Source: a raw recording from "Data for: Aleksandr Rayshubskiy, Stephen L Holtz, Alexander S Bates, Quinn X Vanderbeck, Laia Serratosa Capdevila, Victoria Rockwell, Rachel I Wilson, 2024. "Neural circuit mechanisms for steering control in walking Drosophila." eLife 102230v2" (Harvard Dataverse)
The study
The paper concerns neural control of steering in walking Drosophila. This deposit holds 177 two-photon trials of the central complex, each 60.5 s, from four experimental and four control flies. The collection appears intended to compare E-PG compass neuron activity around puffs meant to activate P-EN1 neurons with that in controls lacking the P-EN1 driver; this is inferred from file names.

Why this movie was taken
It is one routine trial (experimental fly 22, trial 19), not selected for its content. The living fly is probably tethered on a ball; walking is not shown. Inferred genotype: GCaMP6f in E-PG neurons, the ATP-gated channel P2X2 in P-EN1 neurons. Top: green, channel 1 (probably GCaMP6f); magenta, red detector, source unknown. Bottom: green dF/F of the same field, black-red-yellow-white for 0 to 1.0, relative to each pixel's 20th percentile. An inferred pump puff (presumably ATP; dose and site unrecorded) comes at 13.5 s. There are 250 frames, 0.2421 s apart, each averaging 3 volumes of 16 planes, so depths overlap. Smoothed, no motion correction: brain movement can alter dF/F, and noise can mottle dim areas. The neuropil is not named; scale and orientation are unknown.

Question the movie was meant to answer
Does the calcium signal change in level or position during the trial, and does any change relate in time to the puff?

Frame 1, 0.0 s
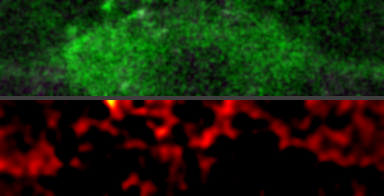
E-PG neurons are the fly's compass cells. In other work, their dendrites tile the ellipsoid body, where recurrent excitation and broad inhibition hold one local bump of activity that tracks heading, and their axons copy it to the protocerebral bridge. P-EN1 neurons receive heading and turning signals in the bridge and project back to the ellipsoid body with an angular offset, so greater activity on one side pushes the bump around as the fly turns. Here P-EN1 cells probably carry P2X2, a cation channel that fly neurons normally lack, so an ATP puff at 13.5 s should depolarize them and may shift the E-PG bump.

Before that test, GCaMP outlines a broad, arched neuropil around a dimmer centre, one flank brighter than the other. That asymmetry need not mean activity, because arbor density, expression and depth also set raw brightness. The dF/F map is more informative: much of both flanks sits near or below baseline, while weak patches lie along the upper arch and in dim tissue outside it, where noise is likely. The E-PG population therefore shows no clear, compact bump now. The small peak at the upper edge could be one active process or brain movement.

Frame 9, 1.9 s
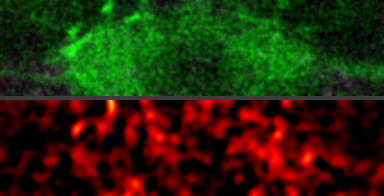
E-PG neurons show no more than a weak, diffuse rise over these two seconds, and much of it may not be activity. The dimmer flank starts about 0.2 below its baseline and reaches it by 0.5 to 0.7 s, but the opposite flank brightens over the same half second, and the brain is drifting then. A change shared by both flanks fits tissue settling into the imaging depth better than one sector of the compass switching on; the process along the brighter flank's border sharpens as it happens.

A smaller gain follows. At 1.2 s it lies mainly in the upper part of the dimmer flank, and by 1.7 to 1.9 s weak positive signal reaches a dF/F of roughly 0.1 to 0.15 in mid-flank while its lower part stays below 0.1. GCaMP6f responds within a few tenths of a second, so if this is real, firing is building gradually, as when recurrent excitation begins to strengthen one sector. The other flank also carries scattered positive patches, so this is not yet a compact bump.

The peak at the upper edge persists throughout, so it is not a brief burst. The puff is over 11 s away, so these changes are spontaneous with respect to it.

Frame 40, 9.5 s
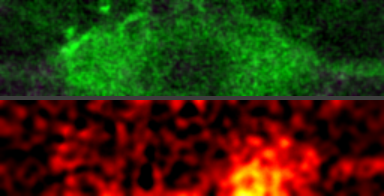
E-PG activity has now gathered into one sector of the dimmer flank, the first bump-like pattern in this trial. It builds as an uneven ramp: the lower flank averages a dF/F of only about 0.1 at 3.2 s, rises to about 0.27 at 4.4 s and 0.34 at 5.3 s, sags to under 0.2 at 5.8 to 6.1 s, forms a clear patch of about 0.35 by 7.0 s, dips briefly at 7.3 s, and reaches about 0.55 by 9.5 s, peaking at 0.7 to 0.8 in the flank's lower, inner part. At 8.3 s only the middle of the flank weakens, while the lower part holds. Raw GCaMP brightens too, and the other flank stays weak, as expected if recurrent excitation sustains one sector and broad inhibition restrains the rest.

The climb probably reflects increasing firing; in other work E-PG bump amplitude rises with turning speed (PMC5440168), though walking is not shown here. Brain movement fits poorly, because the opposite flank changes by only a few percent.

The field cuts off the bump, so its true centre is unknown. The upper-edge peak fades by 5.8 s as its process settles, favouring movement over activity there. This bump forms several seconds before the puff, so P2X2 activation cannot explain it.

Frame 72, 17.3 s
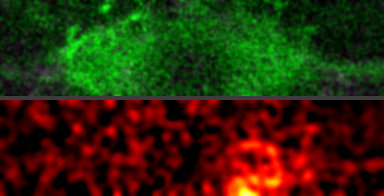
E-PG activity surges just after the puff to its highest level so far, in the sector where the bump already sat. From 10.7 to 13.1 s the lower part of the dimmer flank fluctuates around a mean dF/F of about 0.35. It climbs to 0.67 in the frame at 13.4 s, which probably began before the puff at 13.5 s, and eases to 0.5 at 13.6 s. By 13.8 s it jumps to about 0.87 and stays above 0.8 through 14.3 s, exceeding 1.0 along the cropped edge.

Activity pulls toward that edge during the surge, then spreads up the flank at 14.8 to 15.3 s at a lower level, and falls to about 0.17 by 16.3 s. It partly recovers to 0.44 by 17.3 s. The opposite flank stays within a few percent of baseline throughout, so brain movement does not explain the surge.

P2X2 drive of P-EN1 cells is a likely cause: activating P-EN neurons excites E-PG cells in isolated brains (PMC5440168). In three other trials with the P-EN1 driver, all ten puffs raised activity in a similar lower, inner sector within about 1.2 s, often pulling the bump from elsewhere, whereas eight puffs in one control trial had no consistent effect. Here the bump was already near that sector, which would leave little room for a visible jump. Because it was rising before the puff and there is only one puff, a spontaneous peak cannot be excluded. The fall by 16.3 s fits a drive that wears off, though similar dips came earlier.

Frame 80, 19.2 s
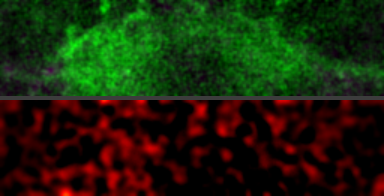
The E-PG bump spreads and then collapses in the sector it has held since before the puff. Activity peaks at the cropped edge of the dimmer flank at 17.3 to 17.5 s, dips at 17.7 s, and by 18.0 s fills more of that flank, so more E-PG arbors are probably recruited. By 18.2 s dF/F has fallen by more than half. A weak residue flickers until 19.0 s, and at 19.2 s the flank is mostly at or below baseline.

This first drop is near the fastest GCaMP6f decay, so firing probably stopped abruptly, though a small depth shift could add to it. The bump may have been suppressed by inhibition or rotated beyond the crop. Weak dF/F and slightly brighter raw GCaMP at 19.2 s hint at activity in the opposite flank, but the gain is only a few percent and one frame cannot establish a jump.

The collapse starts over 4 s after the puff and well after the post-puff surge had faded, so it is not a direct P2X2 response. Lingering ATP or a spontaneous heading change are only possibilities.

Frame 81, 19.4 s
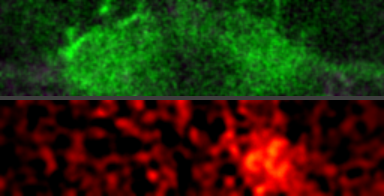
E-PG activity returns to the dimmer flank within one frame. A compact patch in the middle and outer part of its lower half rises from near or below baseline to a dF/F of about 0.5, and raw GCaMP brightens there too. GCaMP6f can rise this fast during a burst, so the same sector may have reignited once inhibition eased, with recurrent excitation rebuilding the bump. Alternatively, the heading signal may have swung back from beyond the crop, although the patch does not start at the cropped edge.

The process bordering the brighter flank sharpens in this same frame, so a small depth shift may exaggerate the step. It is unlikely to cause it, because raw GCaMP in the opposite flank changes by only a few percent while the dimmer flank gains about 30%.

The opposite flank's weak gain recedes at once, so the hint of a jump there is not supported. The return comes almost 6 s after the puff, too late to suggest direct P2X2 drive.

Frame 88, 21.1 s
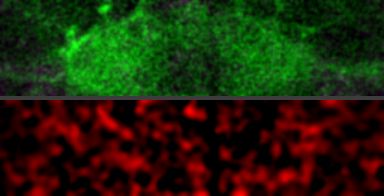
The reignited E-PG bump lasts barely a second and a half, pulsing before it collapses again. Activity in the dimmer flank climbs to a dF/F peak of about 0.9 by 19.7 s, eases at 19.9 s, and peaks again at 20.2 s, now low in the flank along the cropped edge. By 20.4 s it is weaker and stronger inward than outward; it rallies at 20.7 s, is patchy at 20.9 s and falls to about 0.1 at 21.1 s.

The opposite flank stays within a few percent of baseline, so the pulses and the decline are probably real changes in firing. The last fall takes about half a second, close to what GCaMP6f decay allows, so drive to this sector probably stopped soon after 20.7 s.

The move toward the edge and inward before the loss fits a bump rotating out of view as the fly turns, but fading of its outer part would look similar. The opposite flank gains only weak, scattered signal, so no jump is shown. At 7 s or more after the puff, spontaneous dynamics remain likelier than direct P2X2 drive.

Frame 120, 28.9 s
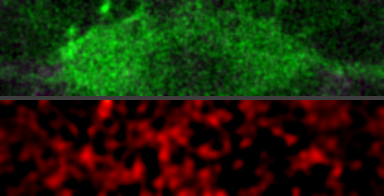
The E-PG bump keeps re-forming in the same part of the dimmer flank, so its position seems more stable than its strength. Cycles are short, with near-complete losses at 21.6, 22.6 and 23.3 s separated by brief returns, the first peaking at about 0.5 at 22.1 to 22.4 s. A steadier patch lasts from 24.1 to 25.0 s, nearly vanishes for one frame at 25.3 s, and gives the strongest burst of the interval at 25.5 s, with a dF/F peak of about 0.7. It is gone again by 26.2 s, returns to about 0.7 at 27.5 s, and persists mainly along the cropped edge until 28.4 s. One frame later, at 28.7 s, the whole flank lies below baseline, and it is still silent at 28.9 s.

Steady visual or self-motion input probably marks this sector, while fluctuating excitability or inhibition sets firing. Alternatively, the bump swings repeatedly across the crop; its final retreat to the edge before vanishing would fit that. Brain movement fits less well, because the opposite flank barely changes and the border process is sharp both with the bump (22.4 s) and without it (26.2 s).

The opposite flank gains no bump. Repeated bursts 8 to 15 s after the single puff look like ongoing circuit dynamics rather than direct P-EN1 drive.

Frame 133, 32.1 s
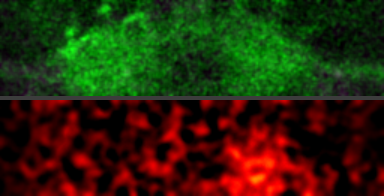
The E-PG bump re-forms in the dimmer flank after roughly two seconds of quiet. At 29.4 and 29.9 s much of that flank lies below baseline, and only small, changing patches appear at 30.6 and 31.1 s. Activity then rises within half a second: by 31.6 s it lines the cropped edge, strongest toward the outside, and by 32.1 s it extends upward into the flank with a dF/F peak of about 0.5, while raw GCaMP brightens.

This edge-first entry gives some support to a bump rotating in from beyond the crop, although recurrent excitation could also start at the edge and recruit neighbouring arbors. The border process is sharp through both the quiet and the onset at 31.6 s, so the onset is probably real activity. Its changed shape at 32.1 s means depth could exaggerate the later spread.

The opposite flank shows only flickering patches. At 18 s after the puff, the return to the familiar sector looks spontaneous.

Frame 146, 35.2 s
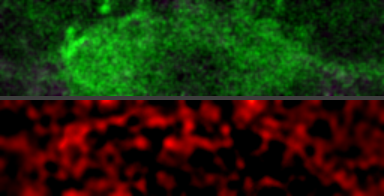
The E-PG bump withdraws toward the cropped edge of the dimmer flank, pulses there three times, then disappears. At 32.6 s its upper part weakens, and by 33.0 s the edge climbs to a dF/F peak of about 0.8 to 0.9 while the flank above falls to near baseline. Activity that strengthens in one place as it fades next door is not simple dimming: the bump probably rotated outward, reversing its entry at 31.6 to 32.1 s, or stronger inhibition narrowed it.

The edge then falls almost silent at 33.8 s, lights again at 34.0 s, leaves only a small spot at 34.3 s, and pulses a third time at 34.7 to 35.0 s before the flank returns to baseline at 35.2 s. Pulses confined to the edge suggest that the bump's centre stays near or beyond the crop while its strength varies, or that it swings briefly in and out of view.

The third pulse is slightly less certain, because the upper-edge process and the opposite flank's border brighten with it, suggesting some movement, but it lasts two frames and raw GCaMP in the opposite flank barely changes. The weak patches now along the arch and opposite flank are not a relocated bump. More than 20 s after the puff, this looks like ongoing spontaneous dynamics.

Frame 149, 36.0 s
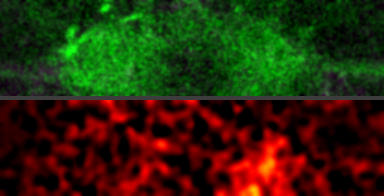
The E-PG bump reignites in its usual sector of the dimmer flank after a silence of only about half a second. At 35.5 s the lower flank is still mostly below baseline. At 35.7 s, weak activity appears both along the cropped edge and partway up the flank, and by 36.0 s these patches have merged into one territory with a dF/F of about 0.6, while raw GCaMP brightens there.

Unlike the edge-first return at 31.6 s, this onset has no clear direction. It fits local reignition, with recurrent excitation recruiting neighbouring arbors once inhibition eases, at least as well as a bump rotating in from beyond the crop.

The border and arch processes change at 35.7 s, so a depth shift may contribute to the first step. They then change little while the bump strengthens, so the larger step is probably real firing. The opposite flank stays patchy. Over 22 s after the puff, this again looks spontaneous.

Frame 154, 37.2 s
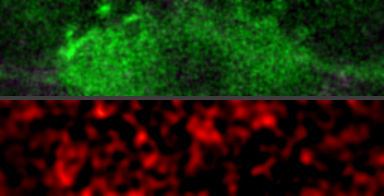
The E-PG bump winds down within its usual sector, so this reignition, like the one at 19.4 s, lasts only about a second. At 36.2 s activity in the dimmer flank breaks into smaller peaks, and by 36.4 s it is concentrated near the cropped edge at a dF/F of about 0.5 to 0.6. Weaker signal covers more of the flank again at 36.7 s, only scattered patches remain at 36.9 s, and most of the lower flank is below baseline by 37.2 s.

Spread over about a second, this loss is slower than GCaMP6f's own decay, so firing probably waned in steps as excitation lost ground to inhibition. The edge does not strengthen as the flank empties, unlike at 33.0 s, so fading in place fits better than rotation out of view. The border process lengthens and then shortens, so small depth shifts may add to the unevenness.

Weak patches on the arch and opposite flank at 37.2 s resemble earlier flicker, not a relocated bump.

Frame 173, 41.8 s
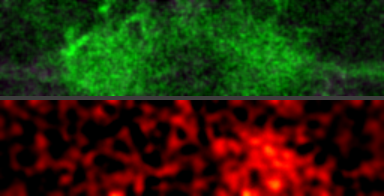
The E-PG bump returns broadly to its familiar sector after more than four seconds of mostly weak, flickering activity. A small patch appears at the inner cropped edge at 37.9 s. At 39.4 s much of the lower flank is below baseline, at 39.6 s a diffuse band runs from the arch down the dimmer flank at a dF/F peak of about 0.4, and at 39.8 s the flank is below baseline again. Weak activity at 40.1 to 40.6 s reaches about 0.45 near the inner edge. Then, at 40.8 and 41.1 s, nearly the whole flank and part of the centre fall well below baseline, to about -0.24. By 41.8 s a broad patch fills the middle and lower flank at a peak of about 0.5, and raw GCaMP brightens.

The one-frame return at 39.6 s is close to GCaMP6f's limit, so it is at most a brief burst that failed to become self-sustaining. The opposite flank stays near its baseline during the 41.1 s loss, so suppression was probably regional, or the bump had moved beyond the crop. Release from inhibition could let recurrent excitation rebuild it quickly, although the border process changes shape, so depth shifts may exaggerate the swing. At 28 s after the puff, spontaneous dynamics remain likeliest.

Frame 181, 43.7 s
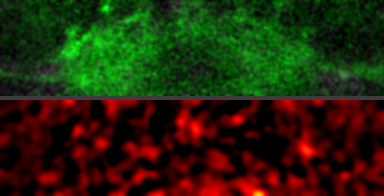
The E-PG bump appears to slide from mid-flank toward the cropped edge, with one abrupt interruption. At 42.0 s activity remains in the middle of the dimmer flank while its lower part is near or below baseline. By 42.5 s it has moved lower, and at 42.8 s it concentrates lower still, peaking at a dF/F of about 0.65 to 0.75 as the upper flank weakens. As at 33.0 s, strengthening in one place while the neighbouring part fades fits outward rotation better than simple dimming.

The near-complete loss at 43.0 s lasts a single frame and fits rotation less well: arbors left behind should still glow while GCaMP6f decays, so brief suppression plus a small depth shift is plausible, as the border process changes shape then too. By 43.2 s activity is already back, strongest in the flank's inner, lower part. By 43.5 s it is largely confined to the cropped edge, where it persists at 43.7 s below a mostly quiet flank. The bump's centre probably now lies beyond the crop. The opposite flank gains only scattered patches.

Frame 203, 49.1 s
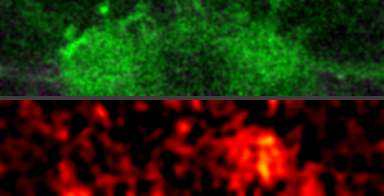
The E-PG bump re-enters low in the dimmer flank and then moves up into it, after its deepest, most sustained silence of recent seconds. The flank is quiet from 44.0 to 44.5 s, weak activity lines the cropped edge at 44.7 to 44.9 s, and by 45.2 to 45.4 s nearly the whole flank is below baseline, reaching about -0.2, while the other flank keeps its usual flicker, so the loss is regional. It stays mostly quiet through 48.1 s, with only small patches near the edge.

At 48.4 s a compact patch with a dF/F peak of about 0.7 or more appears within one frame low in the flank, and raw GCaMP brightens. It weakens at 48.6 s, and by 48.8 to 49.1 s activity sits in mid-flank, again about 0.6, while the cropped edge has fallen to near baseline. Strengthening in mid-flank as the edge empties is the reverse of the slides seen at 33.0 and 42.8 s, and it fits a bump rotating into view over about 0.7 s. Local reignition followed by a change in which arbors are active remains possible.

The opposite flank does not brighten with this return, so movement of the brain alone is unlikely. Over 34 s after the puff, this looks spontaneous.

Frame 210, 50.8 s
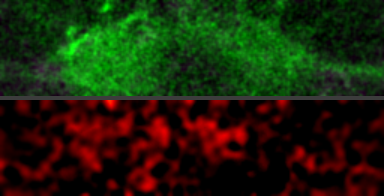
The E-PG bump peaks within its usual sector, then weakens in uneven steps and collapses. At 49.3 s the middle and lower dimmer flank nears the top of the dF/F range, and raw GCaMP brightens with it. One frame later the signal has roughly halved but still spans the flank. It partly recovers to about 0.5 at 50.1 and 50.5 s, sags at 50.3 s, and is gone from most of the flank by 50.8 s.

Much of this bump lies inside the field and the cropped edge never strengthens as the flank fades, so changing firing in place fits better than rotation out of view. Recurrent excitation may hold the sector while inhibition or arousal sets its strength. The bordering processes change shape at 49.3 and 49.6 s, so depth shifts could sharpen that first drop.

The weak patch left toward the arch at 50.8 s is no stronger than flicker in the opposite flank, so it does not show the bump moving inward. At 37 s after the puff, nothing ties this cycle to P-EN1 drive.

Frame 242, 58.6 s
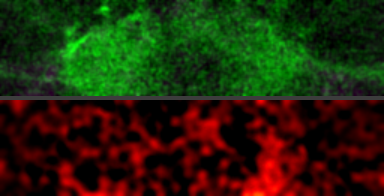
The E-PG bump is mostly weak or absent for several seconds, then partly rebuilds in its familiar sector. Activity flashes at the cropped edge of the dimmer flank at 52.0 s, with a dF/F peak of about 0.65, but for one frame only; it is near baseline just before and just after. The flank then stays quiet from 52.2 s and lies below baseline at 53.5 and 54.2 to 54.7 s, its longest silence in this stretch. From 54.9 s a weak, broad return averages only 0.1 to 0.2, ends as a small spot on the edge at 56.6 s, and is gone by 57.3 s. At 58.3 to 58.6 s activity again extends from the edge up the flank, with slightly brighter raw GCaMP.

The return around 55.9 s is less certain, because the arch brightens too and the border process changes shape. That process is similarly sharp at 53.5 s without the bump and at 58.6 s with it, so the latest return is probably real firing.

Recurrent excitation and a steady heading cue could keep restoring this sector as inhibition or arousal varies, though rotation across the crop remains possible. Averages here are well below those within a few seconds of the puff, so no lasting P-EN1-driven gain or shift is evident in the visible arc 45 s later.

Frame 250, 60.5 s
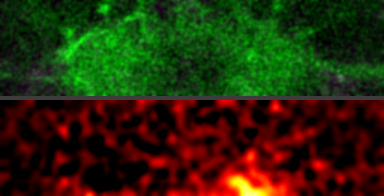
The E-PG bump collapses and reignites once more, ending the trial at a strong level in the sector it has favoured since before the puff. At 58.8 s activity breaks into small peaks, and one frame later, at 59.0 s, nearly the whole dimmer flank is below baseline; it stays so at 59.3 s. That loss extends into dim tissue outside the flank as the border process breaks up, so a depth shift may exaggerate it. A weak return at 59.5 s fades by 59.8 s.

Weak activity lines the cropped edge at 60.3 s, then one frame later the lower, inner flank nears a dF/F peak of 0.9 and raw GCaMP brightens. The border process stays long across this step and the opposite flank does not brighten, so it is probably a real burst, through local recurrent excitation or rotation into view.

Across the trial, bump strength varies far more than visible position. The strongest and most sustained activity, at 13.8 to 14.3 s, came just after the only puff and hugged this same edge. That timing and place fit P-EN1 drive, but the bump was already present and rising, so one trial cannot prove it.

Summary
E-PG compass neurons probably represent heading as a local activity bump in the ellipsoid body, though this neuropil is unnamed. In other work, recurrent excitation sustains the bump, broad inhibition confines it, and P-EN neurons excite E-PG cells (PMC5440168) and help rotate the bump.

Here GCaMP showed no clear bump at 0.0 s, and much of the brightening by 1.9 s was shared by both flanks. Activity in the dimmer flank then ramped up, was bump-like by 7.0 s and stronger at 9.5 s. It was rising again at 13.4 s, then surged after the inferred puff to its highest level of the trial at 13.8 to 14.3 s, along the cropped edge. It spread up the flank while weakening, fell by 16.3 s, partly recovered, collapsed at 18.2 s and reignited at 19.4 s.

The same sector then repeatedly lost and regained activity, often within a second, with quiet periods near 28.7–31.3, 45.2–48.1 and 52.2–54.7 s and strong bursts at 25.5, 33.0, 34.7, 49.3 and 60.5 s. Some changes looked like movement toward, from or across the cropped edge (31.6–33.0, 42.0–43.7 and 48.4–49.1 s). The opposite flank never gained a sustained bump.

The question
Yes for level, with a probable link to the puff. The lower dimmer flank averages a dF/F of about 0.35 over 10.7–13.1 s and about 0.85 at 13.8–14.3 s, the highest three-frame average in the trial, starting about 0.3 s after the puff. It remains near 0.5 to 0.6 until 15.6 s and is about 0.17 by 16.3 s. Position changes little: activity pulls toward the cropped edge during the surge.

P-EN1 drive is likely but not proven by this trial. In three other trials with the P-EN1 driver, all ten puffs raised activity in a similar edge sector within about 1.2 s, often pulling the bump there from elsewhere; eight puffs in one control trial had no consistent effect. Against this, the bump here already lay near that sector and was rising before the puff, there is only one puff, and that control fly showed little bump activity at any time. Later cycles, many seconds after the puff, look spontaneous.

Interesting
First, the puff seems to strengthen a bump that was already close to the place it drives. If each puff pulls the bump toward one sector, the effect should be a jump when the bump starts elsewhere and mainly a gain in strength when it starts nearby. I am moderately sure; puffing this fly repeatedly with the bump at different angles would test it.

Second, bump strength varies much more than visible position. Arousal, walking or inhibition may scale the bump while a heading cue holds its sector. Brain movement is an unlikely general cause, because the opposite flank varies by only a few percent and the sharpness of its border process does not follow the bump. I am fairly sure of the pattern but not the cause. Recording walking and the whole ring would test it.

Third, some cycles seem to move and others to ignite in place. Activity strengthens at the edge as the neighbouring flank fades at 33.0 and 42.8 s, and moves from the edge into mid-flank at 48.4–49.1 s, whereas at 36.0 s patches merge without clear direction. Rotation and local gain changes may both occur. I am weakly to moderately sure; a full-ring view with ball tracking would separate them.

Fourth, the brighter flank stays only patchy. The fly may rarely have represented those headings, or high resting fluorescence may mute dF/F there. Rotating a visual cue through all headings would distinguish these.

